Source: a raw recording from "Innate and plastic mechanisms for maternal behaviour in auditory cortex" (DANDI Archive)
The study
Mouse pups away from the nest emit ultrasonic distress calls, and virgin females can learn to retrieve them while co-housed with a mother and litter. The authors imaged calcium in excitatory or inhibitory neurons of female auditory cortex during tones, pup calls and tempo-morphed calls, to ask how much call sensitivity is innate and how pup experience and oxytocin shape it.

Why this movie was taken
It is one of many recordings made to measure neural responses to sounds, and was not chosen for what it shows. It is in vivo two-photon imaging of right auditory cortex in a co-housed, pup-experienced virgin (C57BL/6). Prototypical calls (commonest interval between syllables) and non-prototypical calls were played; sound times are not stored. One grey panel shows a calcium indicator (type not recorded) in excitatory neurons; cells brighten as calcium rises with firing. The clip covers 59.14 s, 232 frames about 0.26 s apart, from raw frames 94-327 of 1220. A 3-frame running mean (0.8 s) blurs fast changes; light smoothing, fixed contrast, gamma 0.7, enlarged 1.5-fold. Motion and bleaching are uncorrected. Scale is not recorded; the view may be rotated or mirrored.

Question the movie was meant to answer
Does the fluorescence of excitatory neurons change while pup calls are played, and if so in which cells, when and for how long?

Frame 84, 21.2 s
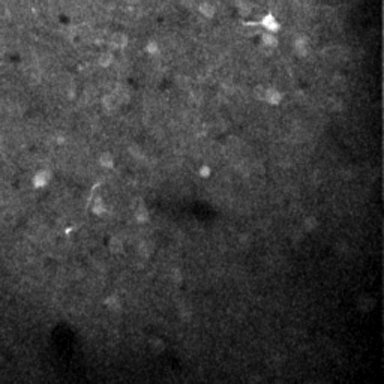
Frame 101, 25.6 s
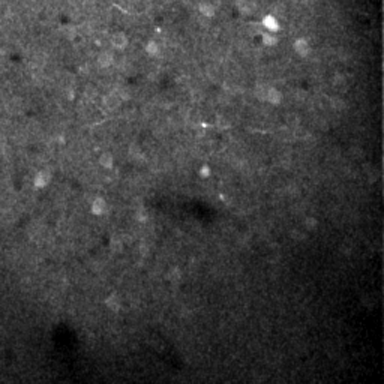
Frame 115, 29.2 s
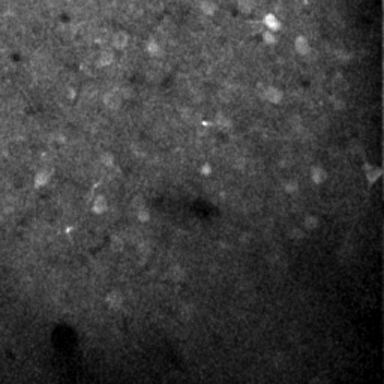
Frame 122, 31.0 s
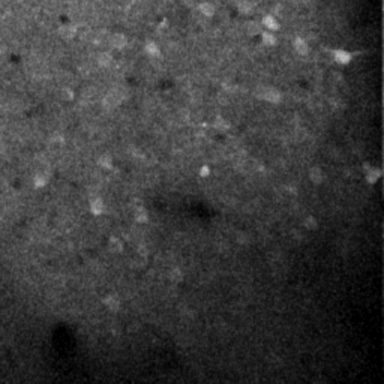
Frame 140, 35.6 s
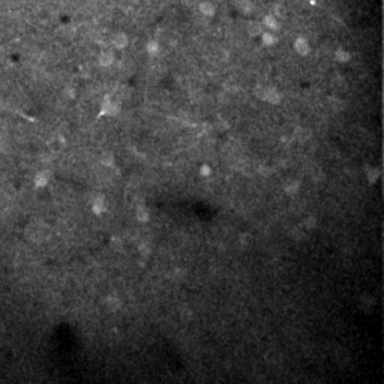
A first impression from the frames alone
One excitatory neuron fires at nearly even intervals of about 11 s, strong first and last and weak between. The noted onsets of this cell are about 20.5, 32.0, 42.8 and 54.5 s, so its intervals are about 11.5, 10.8 and 11.7 s. The bursts at 20.5 and 54.5 s clip and light the side process; the middle two are much smaller. The soma touching it does not share these rises. The pooled test in the summary found no regular repeat, but pooling would hide one regular cell. The neuron could follow an evenly repeated sound with variable gain, which would make it a candidate call-responsive cell. It could also have a slow intrinsic or network rhythm, or show chance regularity. Only three intervals exist, the cell was picked after the fact from many, and no burst was noted near 9 s where the pattern would place one.

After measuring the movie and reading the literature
A neuron's 11-second rhythm is not established
One auditory-cortex neuron seemed to fire every 11 seconds, but only three of its four bursts are secure, smaller rises break the pattern, and the same cell shows no such rhythm in another recording.

The tests that would settle this could not be run: no sound times are stored, and only 59 s of the recording is available. What follows concerns one cell in two clips.

The neuron is real and strikingly active. It lies against another soma but has its own time course. For 20 s it is near baseline; at 20.2 s it rises at least 14-fold, clipping the display and lighting its side process. It fires again at 42.2 s (4-fold) and 54.0 s (about 10-fold). Control cells are steady or slightly falling at the last two, and the maps of change are confined to this cell, so 3 of 4 claimed bursts are secure calcium events.

The fourth, at 32.0 s, is ambiguous. Frames 123-126 smear, and a quiet neighbour loses up to a third of its contrast. The rise begins inside the smear and peaks as the image sharpens. Against the level just before, it is 1.2-fold. It is nevertheless centred on this soma and larger than in control cells, so a modest true rise remains possible. A like dip and recovery at 34.8 s is matched by a control soma and looks like motion.

The list of four omits other rises, including one at 52.0 s that is confined to the soma while the touching cell falls. Every rise above 4, 6 or 8 SD gives interval CVs of 0.61, 0.57 and 0.51; CV 0.08 appears only at 10-13 SD. Even four-onset spacing was found in 1 of 7 eligible ROIs. By chance this would be uncommon (1.8-3.9%) if the list is taken as given, but common (about 55%, an upper bound) if four rises may be chosen. A planted 11.3 s rhythm of moderate gain was recovered in over 90% of runs at 6 SD, but with very variable gain in only 47%, so such a rhythm is not excluded.

The same cell in rec_15980622 gives one main burst at 16.9 s, a lesser rise at 21.0 s, and none detected for the remaining 38 s. A standing 11 s rhythm should have continued; a stimulus-bound one need not, because the calls played differed.

Could processing produce the finding? The 3-frame mean blurs onsets by under a second and cannot create 11 s spacing. Uncorrected motion affects the 32 s rise, clipping hides peak sizes, and the short excerpt limits the case to three intervals.

Sparse bursting in auditory cortex is documented, with spontaneous rates near this cell's. The source paper was not open. I conclude that the bursts are genuine and ordinary and that the regularity is not established; their cause is untested.

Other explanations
1. Variable-gain responses to an evenly repeated call: about 8%. For: 4 onsets with CV 0.08, and a soma-confined 32 s rise. Against: the cell is silent for the first 20 s, and has one main burst in 59 s of rec_15980622. The file length (1220 = 20 + 1200) fits trials of 20 or 40 frames (5.12 or 10.24 s), but that is my guess and does not suit the intervals well. Pooled onsets showed no excess at 5.12, 10.24 or 11.3 s, but this test missed planted locking and so does not count.
2. Slow intrinsic or network rhythm: about 4%. Against: 20 s of silence, and about 38 s without a detected rise in rec_15980622.
3. All rises are motion: under 1%. Three bursts are 4- to 14-fold with steady or falling control cells. The neighbour's contrast did dip to 0.73 at 21.5 s, while five other cells stayed at 0.98 or above.
4. Bleed from the touching cell: excluded for the three secure bursts (time courses differ; soma-confined maps).

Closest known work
Nearest, opened: PMC10703882 (passages read). Sparse auditory-cortex neurons with bursts, including spontaneous burst rates of median 0.025-0.04 Hz. Same: rare strong bursts in single cells; three secure bursts in 59 s is about 0.05 Hz. Differs: trained male mice, multitone sounds, patch recordings; the passages read report no rhythm. Nothing established here is left as new.
Others, opened in passages: PMC7459331, about 5% of layer 2/3 cells burst to trained sounds; differs: reliable evoked bursts, known sound times. PMC2214813, sparse sound responses in awake rat auditory cortex; differs: electrophysiology. PMC5830453, pup-call responses of tagged cells in naive females and mothers; differs: patch recordings, known stimuli. PMC7318612, depth motion causes intensity fluctuations in two-photon traces; same concern as at 31-35 s; differs: synaptic boutons in V1. PMC8387235, co-housed virgins' auditory-cortex responses increase; differs: units and photometry.

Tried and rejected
Pooled-onset periodicity (3-16 s) was negative in 4 of 4 movies, but planted 11.3 s locking of 25% of events was not recovered as the best period, so its negative result does not count. A single-cell planted control replaced it (a first attempt in a check stopped with a script error after the difference maps). The random-onset test of the four-event list alone (p 0.005-0.03 per cell) ignores event selection. The any-four null is an upper bound. The first reader's check at 66, 77 and 88 s could not be done on the clip. I first took the whole 32 s rise for motion; the maps in a check leave a modest real rise possible.

